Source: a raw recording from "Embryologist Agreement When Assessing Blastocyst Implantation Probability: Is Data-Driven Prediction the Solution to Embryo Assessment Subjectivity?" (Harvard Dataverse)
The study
Recordings of human IVF embryos, each in its own microwell, were graded for implantation probability by embryologists and by a model; three embryologists also gave morphology scores. There are no treatment or control groups. This embryo's grade and outcome are not given.

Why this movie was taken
It is one recording of the collection, made to provide embryo videos for grading, and was not chosen for any particular event. One living embryo is filmed in a round microwell of a time-lapse incubator (EmbryoScope-type, inferred). Grey is label-free transmitted light at one focal plane, with no fluorescent marker; the large ring is the well wall. 462 frames, about 15 min apart (slightly uneven), run from 1.2 h to 116.5 h on the instrument's clock (zero inferred to be insemination): frame 100 = 26.0 h, 200 = 50.9 h, 300 = 76.0 h, 400 = 101.0 h. No stimulus or treatment is recorded; insemination method and culture conditions are unknown. Pixel size is not recorded. A later part with no embryo in view was cut. The movie comes from compressed video, shrunk to 360 px, labels blanked, one fixed contrast, no registration; abrupt whole-field shifts in position, focus or brightness are probably instrument or dish handling.

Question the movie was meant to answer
What visible changes, if any, does this embryo undergo during culture, when do they occur, and what could an observer use to grade it?

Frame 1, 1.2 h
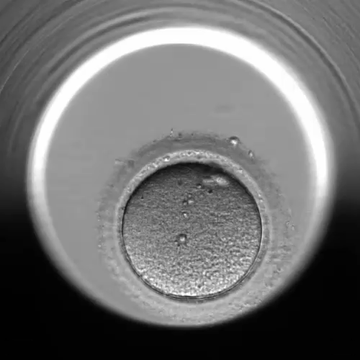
This is a human egg at the very start of development, a single large cell enclosed by the zona pellucida, its glycoprotein coat. If it has been fertilised, the sperm's calcium signal makes it finish meiosis II, shed a second polar body and release cortical granules that harden the zona. Known timing puts two pronuclei at roughly 6 to 10 h and first cleavage near a day. Stored maternal RNA and protein drive the early divisions until the embryonic genome takes over around the 4- to 8-cell stage. Compaction, then a fluid-filled blastocyst with trophectoderm and inner cell mass, should follow by about day 5. The recording lets an observer judge whether, when and how evenly these steps occur.

At 1.2 h the cell is undivided and round, with finely granular ooplasm, a few small refractile inclusions or vacuoles and a smooth cortical outline. It nearly fills its coat, leaving only a narrow perivitelline space in which some granules seem to lie. No pronuclei are visible, as expected this early, so fertilisation cannot yet be confirmed. I cannot identify a polar body; the bright patch near the cortex might be one lying over the egg, or a cytoplasmic feature. The cumulus is largely gone, which suggests, without proving, ICSI.

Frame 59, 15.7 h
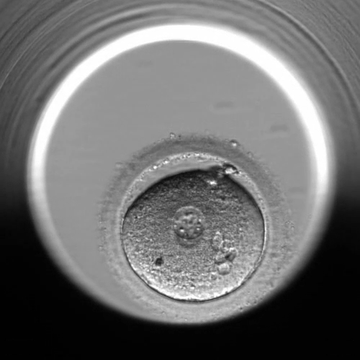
The egg is now a zygote: two pronuclei have formed, met and moved toward the cell centre. A faint trace shows at 6.5 h and two are readable side by side by 7.5 h; they touch by about 9.5 h, are larger, sharper and slightly overlapping at 11.0 h, and overlap broadly by 13.2 h. At 15.7 h one lies almost over the other, so the apparent single nucleus is probably two stacked along the viewing axis. The bright spots inside are nucleolar precursor bodies. In other work, microtubules from the sperm centrosome and dynein draw the pronuclei together while both genomes replicate.

Granular material appears in the perivitelline space from 3.2 to 3.7 h, when a second polar body is expected, but I cannot count polar bodies. The cell then flattens beneath a widened space, most strongly around 7 to 9 h, probably through cortical remodelling and slight shrinkage. Organelles thin out along one cortex, resembling a cytoplasmic halo. A cluster of smooth, rounded bodies emerges from 11.0 h, probably vacuoles; without clear nucleolar bodies, extra small nuclei seem less likely. Graders would note these and confirm two pronuclei from the earlier side-by-side view.

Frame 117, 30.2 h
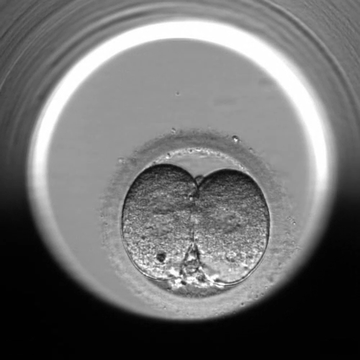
The zygote has completed its first mitosis and is now a two-cell embryo in interphase. At 20.5 h the two pronuclei are offset enough to show both outlines, confirming the stacking suspected earlier. Both are still there, fading, at 22.2 h and gone at 22.5 h, and the peripheral clearing goes with them, so the envelopes have broken down, releasing the chromosomes to a spindle that these optics do not resolve. The cell furrows at 24.7 h and is two similar-sized blastomeres by 25.0 h, probably by an actomyosin ring. They then settle against each other along a broader contact, probably as cortical tension relaxes and adhesion grows. Nuclei are not clearly visible.

Small fragments cluster at one end of the furrow by 25.2 h, probably pinched-off cytoplasm, and are later squeezed into the cleft; a polar body could lie among them. The smooth bodies coalesce within about 45 minutes into one larger sphere by 16.5 h, which then shrinks to about half its width by 22 h and is inherited by one blastomere. Merging, deflating and outlasting the pronuclei all favour a fluid vacuole. Graders would note the timely, fairly even cleavage, the vacuole and modest fragmentation.

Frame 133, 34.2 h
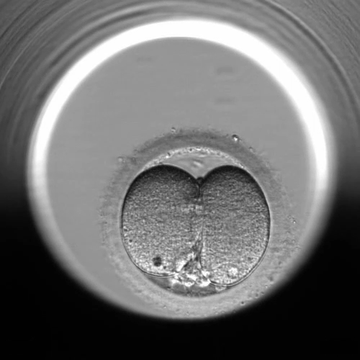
Both blastomeres have left interphase and entered their second mitosis, but neither has cleaved yet. Nuclei too faint to call earlier become readable at 31.0 to 32.2 h: one round nucleus in one blastomere, and two rounded pale areas, one above the other, in the blastomere holding the dark inclusion. The single nucleus is gone by 33.0 h, while the paired areas persist until then and vanish by 33.5 h. The envelopes therefore probably broke down less than an hour apart, as CDK1–cyclin B activity rose separately in each cell.

The cytoplasm becomes evenly granular and the clear cortical zone fills in, much as happened when the pronuclei disappeared, probably because organelles redistribute as the microtubules rebuild into spindles. By 34.2 h the contact line blurs, perhaps as the cells change shape or tilt.

The paired areas suggest binucleation, which graders would flag, though one focal plane cannot prove it. The dark inclusion outlasts the nuclei, so it is not one of them.

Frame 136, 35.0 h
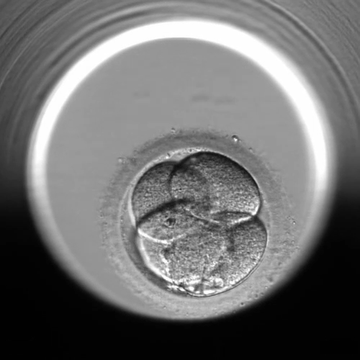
The embryo completes its second round of cleavage and is now most likely a four-cell embryo, because both blastomeres divide within about half an hour. The blastomere that lost its nucleus first divides first: by 34.5 h a furrow indents its outer side and a boundary runs inward. Its sister, with the suspected paired nuclei, is still whole then but divided by 34.7 h. This order fits separate mitotic clocks running slightly out of step, with anaphase activating RhoA and an actomyosin ring in each cell.

The daughters round up and slide over one another into the free perivitelline space. The lens holding the dark inclusion is probably where two sisters overlap, since their outlines cross at its corner. A three-way split, a risk if binucleation produced a multipolar spindle, is therefore less likely but not excluded.

A two-cell stage of roughly 9 h and near-synchronous divisions are generally favourable for grading, though overlap makes daughter sizes uncertain. Fragments remain at the old cleft.

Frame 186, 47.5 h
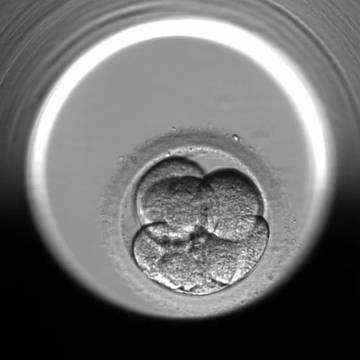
The embryo spends about 11.5 h as a four-cell embryo in interphase, then abruptly reorganises as its third cleavage round most likely begins. From 37.0 to 46.2 h, four blastomeres keep overlapping, roughly tetrahedral positions, one lying deeper. Each early division was therefore probably two-way, which weakens the concern about a three-way split. The pause is not idle: in other human embryos, DNA replicates during this period and, around the 4- to 8-cell stage, control passes from maternal transcripts to the embryonic genome.

The change starts within one 15-minute step. At 46.5 h a new notch parts the lower cells and the blastomere holding the dark inclusion swings up and rounds; by 47.2 h its upper neighbour shows a smaller profile with a second outline behind it, and by 47.5 h a separate arch stands behind the inclusion-bearing cell while new clefts mark the lower group. Rotation alone would not readily explain the smaller profiles, so at least some blastomeres have probably divided, slightly out of step, though overlap prevents a reliable count. The dark inclusion can be followed to 46.5 h and then no longer, and fragments are less conspicuous, perhaps hidden. Graders would note the timely onset and check division synchrony.

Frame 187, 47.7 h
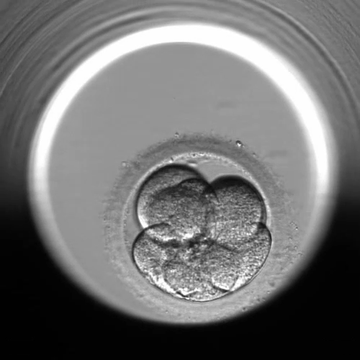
The third cleavage round is still under way, with cells in the upper group changing shape within about 15 minutes while the lower cells hold nearly the same outlines. The overlapping blastomere in the upper group, which had one broad arch for an upper edge, now has a stepped edge: a shallow notch sets off a smaller, rounder dome that reaches across its neighbour. This is probably either a cleavage furrow starting to bite or a newly separated daughter rounding up and sliding over the next cell. Mitotic cortical tension and the actomyosin ring would drive either, but with no furrow traceable through the cytoplasm, I cannot call a completed division.

The lower clefts persist, which supports real cell boundaries there rather than brief ruffling. Differing activity across the embryo suggests that the blastomeres are slightly out of step. No nuclei are readable, and overlap still prevents a reliable count, so graders should wait until the cells settle.

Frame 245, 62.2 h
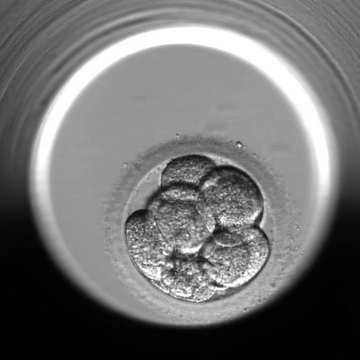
The embryo settles into a multicell stage, most likely around eight cells, then repacks before compaction. By 48.5 h a small dome stands between the two upper blastomeres, and it persists, so the notch at 47.7 h was probably part of a real division. A second outline also shows behind the other upper cell from 48.2 to 48.7 h. The arrangement then barely changes to 52.5 h, suggesting that most of the third round had finished. From 55.0 to 59.7 h the dome cell pushes outward into the perivitelline space and a flanking cell slides along the zona. This takes hours, whereas furrowing takes minutes, so shifting adhesion and cortical tension are the likelier cause.

A faster change comes at 61.2 h: within about 15 minutes the lower blastomere draws into a rounder, sharply outlined body, space opens beneath it, and a lumpy group of small bodies separates at the bottom. Such abrupt rounding could mark entry into mitosis, though no nucleus is readable to prove it; fragments are probably exposed in the lumpy group. At least five sizeable cells are readable at 62.2 h; others may lie deeper. Deep clefts show that E-cadherin-based compaction has not visibly begun. Graders would note uneven profiles and fragmentation, allowing for overlap.

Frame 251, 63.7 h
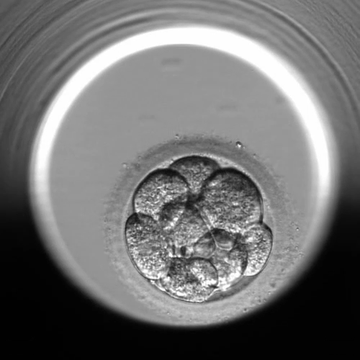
The embryo has most likely begun its fourth cleavage round, with blastomeres dividing one at a time. By 62.5 h, about 15 minutes after it was a single broad profile, the lower cell opposite the fragment cluster shows a curved boundary that separates an outer daughter from an inner one. The boundary lasts to 63.7 h, supporting completed cytokinesis rather than a passing ruffle.

A second rearrangement follows in the upper group. The partly hidden blastomere beside the top cell swells out from 62.7 to 63.2 h until it fills the free perivitelline space, while the central profile shrinks and a small rounded body appears beside it. The pair may be dividing or simply sliding apart; overlap prevents a firm call.

The lumpy bottom group gains a smooth, rounded edge from 63.0 h, so my earlier reading of mainly fragments was probably incomplete: a blastomere lies there too. About eight sizeable profiles are now readable, still deeply cleft and uncompacted. Graders would note uneven sizes and continued, asynchronous division.

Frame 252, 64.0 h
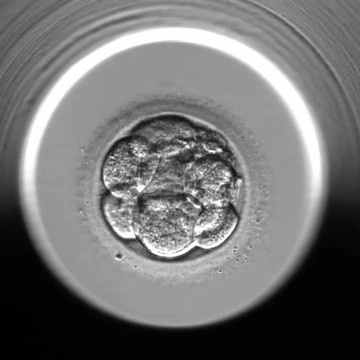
The embryo has most likely been rolled over inside its well, so this abrupt new view is not evidence of another round of division. Within about 15 minutes the whole embryo, zona included, shifts toward the well centre as the well itself moves slightly, and nearly every cell profile changes at once. Blastomeres rearranging themselves would not move the zona, so dish handling is the likelier cause. Individual cells can no longer be matched safely to those in my earlier notes, and a division during this gap cannot be excluded.

The new aspect still shows about seven sizeable, rounded blastomeres with clear clefts, including one large cell and smaller neighbours. Compaction has therefore not visibly begun. Small irregular bodies line one arc beneath the zona, probably fragments that were partly hidden before, so a single orientation can underestimate fragmentation. Graders should use both views for evenness and fragments, but should not time a cleavage from this jump.

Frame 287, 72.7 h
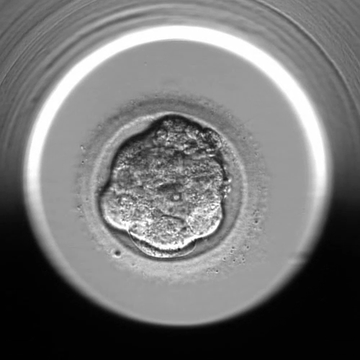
The embryo has begun compaction, turning separate blastomeres into one cohesive mass. Cells first rearrange: from 67.7 to 68.5 h new lines cross the lowest blastomere and a rounded cell becomes readable at the centre, which may mark a division. Rounded outlines still show at 69.0 h; by 69.7 h most boundaries have blurred, and a nearly continuous outline covers much of the embryo by 70.5 h. One blastomere that had lain almost flush then bulges out between 70.7 and 71.2 h and is largely drawn back in by 72.7 h, so joining is not one-way. The mass shrinks away from a stationary zona, widening the perivitelline space. Work on human embryos attributes this mainly to actomyosin tension at outward-facing surfaces, with E-cadherin holding the cells together.

Small bodies stay along one arc, probably fragments not fully incorporated. A vacuole-like sphere is readable in one blastomere from about 66.0 h and darkens as the embryo compacts. From 71.5 h a thin-walled, clear blister lies outside the mass, perhaps a membrane bleb or excluded fragment. Graders would note fairly early, still lobed compaction and what it leaves out.

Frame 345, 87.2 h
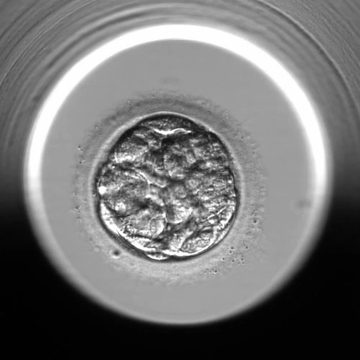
The embryo finishes compacting, then appears to begin cavitating, the step from morula to blastocyst. Adhesion is briefly lost on the way: between 75.7 and 77.2 h one lobe pushes out on the fragment side, and on the other a cell holding the dark sphere, beside a clear bleb, stands proud of the mass before being drawn back. A second bleb comes and goes from 77.7 to 78.7 h. By 80.0 h the embryo is a smooth, nearly borderless morula. The clear blister lasts about 8 h, to 79.2 h, and is gone by 79.7 h; resorption would fit a membrane bleb better than an excluded fragment, though it could also have been hidden.

Boundaries reopen inside the mass by 82.5 h, dark gaps separate cells by 84.7 h, and by 87.2 h the embryo fills the perivitelline space, with thin, flattened profiles at its edge. Simple decompaction could also reveal boundaries, but swelling behind a smooth outer contour favours fluid entry. In other mammalian embryos, tight junctions seal the outer cells, Na⁺/K⁺-ATPase drives ions inward and water follows, forming small pockets that later merge.

The flattened cells are probably early trophectoderm. No single cavity or inner cell mass is readable, and the zona has not clearly thinned. Graders would note thorough compaction and timely cavitation onset; the fragments are now hard to trace, perhaps squeezed against the zona.

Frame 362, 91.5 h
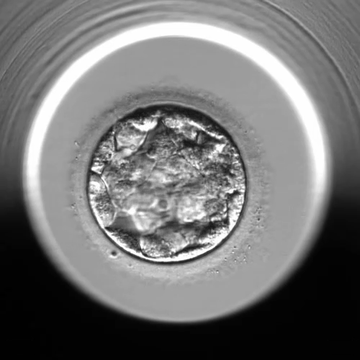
The embryo is now pumping fluid into a real cavity and becoming a blastocyst, after one brief partial collapse. At 88.0 h one side has pulled away from the zona into rounded lobes, but the space is mostly refilled by 88.7 h. Fluid probably leaked through immature tight junctions or was squeezed out by actomyosin contraction, then was replaced once the seal held.

By 90.0 h a clear, smooth-edged pocket has opened near one side, and a second clear area appears opposite it by 90.7 h, supporting fluid entry over the decompaction alternative. By 91.5 h the embryo is about a tenth wider than at 87.2 h and presses evenly against the zona, which may be starting to thin. Its peripheral cells line the clear spaces, as expected of trophectoderm under stretch.

Cells overlying the cavity still hide its full extent, and no inner cell mass can be identified. Graders would note fairly early blastocyst formation and quick recovery from collapse.

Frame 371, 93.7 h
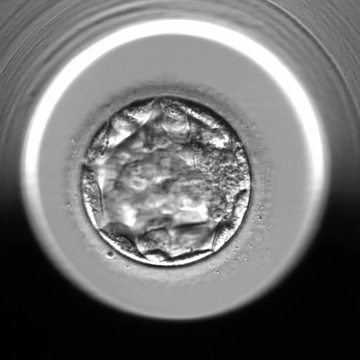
The embryo is expanding as a blastocyst: its fluid pockets are probably joining into one larger cavity. Clear spaces open in sequence around the side opposite the coarsely granular cells, and the strands and cell edges between them retract from 92.7 h, until by 93.7 h a nearly continuous clear crescent follows that wall. The embryo is about 8% wider than at 91.5 h, or roughly a quarter greater in volume if it is spherical, with no collapse seen. Continued ion pumping behind tight junctions would explain this; the pressure flattens the bordering trophectoderm into thin, bowed cells and probably begins to stretch the zona.

One wall cell becomes conspicuously round by 93.2 h, then gives way to flatter profiles by 93.7 h. This is probably mitotic rounding and division, although shifting overlap could mimic it.

The granular cells gathered at one side might include the future inner cell mass, but small vesicle-like bodies there could instead be fragments or dying cells. Graders should await a compact mass.

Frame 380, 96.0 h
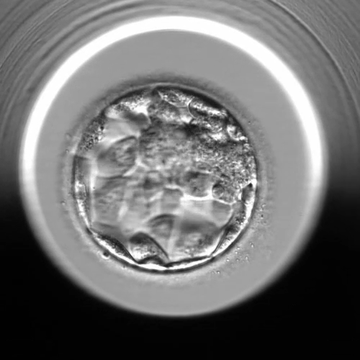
The blastocyst keeps expanding without a visible collapse. It is about 8–9% wider than at 93.7 h, or nearly 30% greater in volume if spherical, so fluid entry still outpaces any leakage. The enlarging cavity spreads and thins the trophectoderm: broad cells with straight, polygonal borders become readable across its face between 94.7 and 96.0 h, as the blurred material that covered it retracts or flattens. This is the appearance expected of a tight-junction epithelium under tension, probably stretching the zona too.

One cell on that face becomes a sharply outlined, rounded body by 94.7 to 95.2 h, then gives way to flatter profiles by 95.7 h. It probably rounded for mitosis, although a bulging cell that relaxed could look the same.

The granular cells now form a more continuous mass with a distinct edge toward the cavity, strengthening the case for an inner cell mass. Overlying trophectoderm could still contribute, and one small round vesicle persists at that edge, perhaps a fragment or dying cell. Graders could begin assessing trophectoderm cell number and evenness, but should wait to score the mass.

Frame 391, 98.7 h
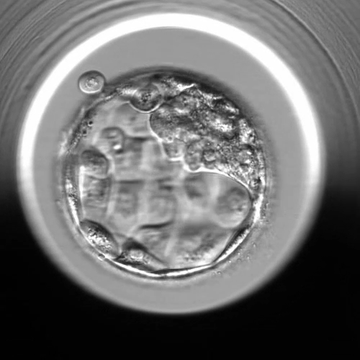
The blastocyst now shows its two lineages clearly. The blurred cells over the cavity draw back toward the granular side from 97.0 h, and by 97.7 h that mass has one continuous, sharp boundary with the fluid. This makes it very probably the inner cell mass beneath polar trophectoderm, held together by cadherin adhesion, although rounded bodies along its edge may be loose cells or fragments. The embryo is 8–10% wider, so pumping continues, and mural trophectoderm spreads into a paving of thin polygonal cells.

One drop-shaped trophectoderm cell, stable to 98.2 h, is replaced by two smaller profiles by 98.7 h, probably by division; a displaced cell could look similar.

A clear sphere appears outside the zona by 98.2 h and is slightly larger by 98.7 h. It may be a trophectoderm bleb squeezed through a small breach, an early step toward hatching, but no connecting neck is visible, so a detached body remains possible. Graders could now score both lineages and check whether the sphere grows.

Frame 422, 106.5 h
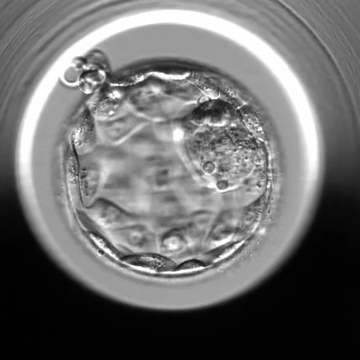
The inner cell mass gathers into a compact, rounded mass while the trophectoderm begins to herniate, probably an early step in hatching. Between 98.7 and 102.7 h the broad granular cap draws into a smooth-edged ball, probably through cell adhesion and cortical tension. By 105.2 to 106.5 h a darker, lobed group sets itself apart at one end, and small spheres persist along its margin; these may be excluded or dying cells. At 104.5 to 105.5 h a thin arm reaches the mass from the trophectoderm near the hernia, gone by 106.0 h; it could be a cytoplasmic string, common in human blastocysts (PMC10366360), or a fold.

The sphere outside the zona enlarges by 100.0 h, and the wall beneath it narrows to a point at its base. It divides into clear vesicles by 103.0 h and a cluster by 105.2 h. Growth at a fixed, tented site makes the detached body considered earlier less likely, and favours cytoplasm squeezed by cavity pressure through a small breach, though the hole itself is unresolved.

The embryo widens by about 5% to 101.5 h, then gives most of the gain back: abrupt shrinkages of about 3% come at 101.7 and 102.5 h, with slower losses to 105 h before a partial recovery. Leakage or contraction now competes with pumping. More, smaller trophectoderm profiles between 101.5 and 102.2 h suggest proliferation. Graders would note a cohesive inner mass and a many-celled trophectoderm.

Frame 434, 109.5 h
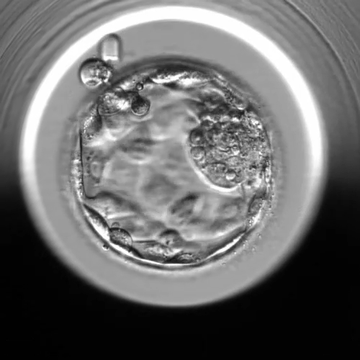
The blastocyst partly collapses and begins to refill, with hatching little advanced. It loses about 5% of its width at 107.5 h and 13% in all by 108.2 h, roughly a third of its volume if spherical, with the largest drop inside one 15-minute step; it then regains about 9% by 109.5 h. Fast loss and slow, steady recovery fit fluid escaping, through strained junctions, the hernia site or contraction of the wall, followed by renewed ion pumping. Which route was used is not visible.

The inner cell mass stays one cohesive body, but between 108.2 and 109.5 h its smooth granular face resolves into many rounded cells, and the dark lobed group at one end blends back in. The separation I noted earlier was therefore not lasting. Cells may be rounding or rearranging as cavity pressure changes, though a slight turn or focus change could also expose them.

The herniated vesicles reorganise into one sphere, and a clear, finger-like bleb appears at 108.5 h, just after the collapse, is longest at 109.0 h and looks shorter or tilted by 109.5 h. Such fluid shapes suggest pressure-driven membrane blebs rather than whole cells emerging.

Beneath the hernia, trophectoderm cells bunch and round from 108.0 h, as expected when the wall loses area, and dark spheres hang into the cavity by 108.7 h. They could be rounded or dividing cells, blebs or dying cells being extruded. Graders should check whether these loose bodies accumulate, and should not score size at the low point.

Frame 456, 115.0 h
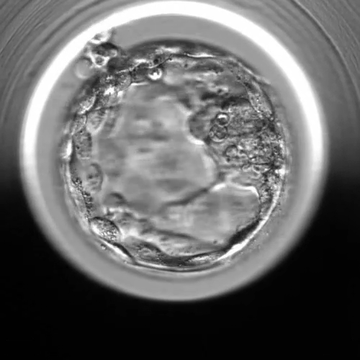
The blastocyst is expanding in cycles of slow filling and fast loss. It keeps refilling after the 108.2 h collapse and is roughly 17% wider by 112.0 h than at 109.5 h, slips back slightly, then loses about 13% of its width between 113.0 and 113.7 h, most of it within half an hour, returning to about its 109.5 h size. This is roughly a third of its volume if spherical. It refills at once, regaining about 12% by 115.0 h. The zona follows the embryo inward, suggesting elastic recoil as pressure falls. Fluid probably leaked through strained junctions or the hernia site, or was expelled by contraction; ion pumping then refilled the cavity.

During shrinkage, trophectoderm cells near the hernia bunch and thicken, then partly flatten on refilling. Three rounded bodies there at 112.2 h leave only one conspicuous bead by 115.0 h, arguing against steady accumulation.

The inner cell mass remains cohesive, but its straight cavity edge becomes lobed from 114.5 h, beside a strand or trophectoderm fold readable since about 110.7 h. Spheres on its face may be rounded or dying cells. The herniated blebs keep reshaping without clear hatching progress. Graders should discount size at the 113.7 h low point but record the repeat: in one large series, two or more collapses after full blastocyst formation went with more aneuploidy (PMC11247853), although these are partial and that study's criteria may differ.

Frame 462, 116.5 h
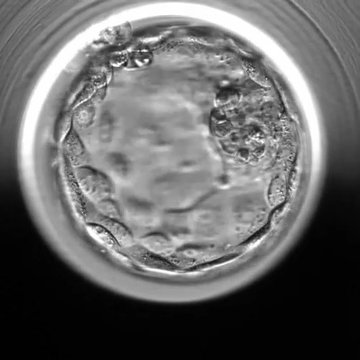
The blastocyst completes its refilling: it is about 7–9% wider than at 115.0 h, roughly a quarter more volume if spherical, with no new collapse seen. It therefore kept its pumping capacity and regained an adequate seal. As the cavity refills, the thickened trophectoderm near the hernia spreads into flatter cells, some with readable nuclei, while two rounded bodies remain side by side there.

The lobe on the inner cell mass swells into a dome at 115.2 h and is gone by 115.5 h, so it was a transient bulge or bleb, not lasting reshaping. By 116.5 h the mass shows a tighter cluster of distinct rounded cells; adhesion and contractility may be gathering them, though a slight turn or focus change could contribute. Some could be dying. The strand or fold persists, thinner.

The herniated blebs keep reshaping and now reach the well wall, but the main body remains inside the zona. Graders could score an expanded blastocyst with early herniation, discounting the recent collapse.

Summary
This human embryo ran first on stored maternal products, then probably increasingly on its own genome, to become a fluid-pumping blastocyst. Two pronuclei were readable by 7.5 h and gone by 22.5 h. The zygote was two cells by 25.0 h and most likely four by 34.7 h. After a long interphase, a third round probably began by 46.5 h and a fourth by 62.5 h, with blastomeres out of step. From about 69 h adhesion and cortical tension probably drew the cells together, with brief setbacks, giving a smooth morula by 80.0 h. Fluid then probably entered behind sealed outer cells: internal gaps opened from 82.5 h, and a clear cavity followed by 90.0 h despite a brief collapse at 88.0 h. Expansion flattened the trophectoderm, while a distinct, very probable inner cell mass was readable by 97.7 h. Clear blebs bulged outside the zona from 98.2 h. The blastocyst then cycled: it lost about 13% of its width by 108.2 h and again between 113.0 and 113.7 h, each time falling fast and refilling over hours, and at 116.5 h it was at its widest, its main body still inside the zona.

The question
The movie answers the descriptive question clearly and the grading question partly. Pronuclear presence (7.5–22.2 h), two early cleavages (25.0 and 34.7 h), compaction (about 69–80 h), cavitation (82.5–90.0 h) and expansion with two lineages (97.7–116.5 h) give usable timings. Graders could also use evenness, fragments, vacuoles, suspected binucleation (31.0–33.0 h), inner-cell-mass cohesion, trophectoderm cell number, early herniation, and the number and recovery of partial collapses. Overall this looks like timely development to an expanded blastocyst with modest fragmentation. Overlap obscures cell counts from 46.5 h, and the embryo's roll at 64.0 h breaks cell tracking. Chromosome content is not visible, and without a grade or outcome these features cannot be tied to implantation.

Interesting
First, one two-cell blastomere seemed to hold two nuclei at 31.0–33.0 h, yet probably divided two ways by 34.7 h. Nuclear errors are common at this stage, in 47% of two-cell embryos in one series (PMC11805727). This could reflect an earlier segregation error, later diluted or carried on as mosaicism. Confidence is low to moderate. Multi-plane imaging with a live DNA dye in donated embryos, then single-cell sequencing, would test it.

Second, blebs left at one fixed site from 98.2 h, well before maximal expansion, suggesting a pre-existing zona weakness, perhaps an ICSI puncture, and two partial collapses followed. I am confident of the collapses and fairly confident of herniation, but unsure of the breach and of any link between them. Repeated collapse has been associated with aneuploidy (PMC11247853), so leakage at the hernia and a weaker epithelium are rival explanations. High-resolution zona imaging, tracer dye during collapse, and comparison of ICSI with conventional IVF would help.

Third, rounded cells and spheres marked the inner cell mass late on, with a transient arm to the trophectoderm at 104.5–105.5 h and a lasting strand or fold from about 110.7 h. The rounded cells could be sorting or dying, and the strands cytoplasmic strings, which are common in human blastocysts (PMC10366360); confidence is low. Lineage, caspase and membrane staining with optical sectioning would distinguish these.

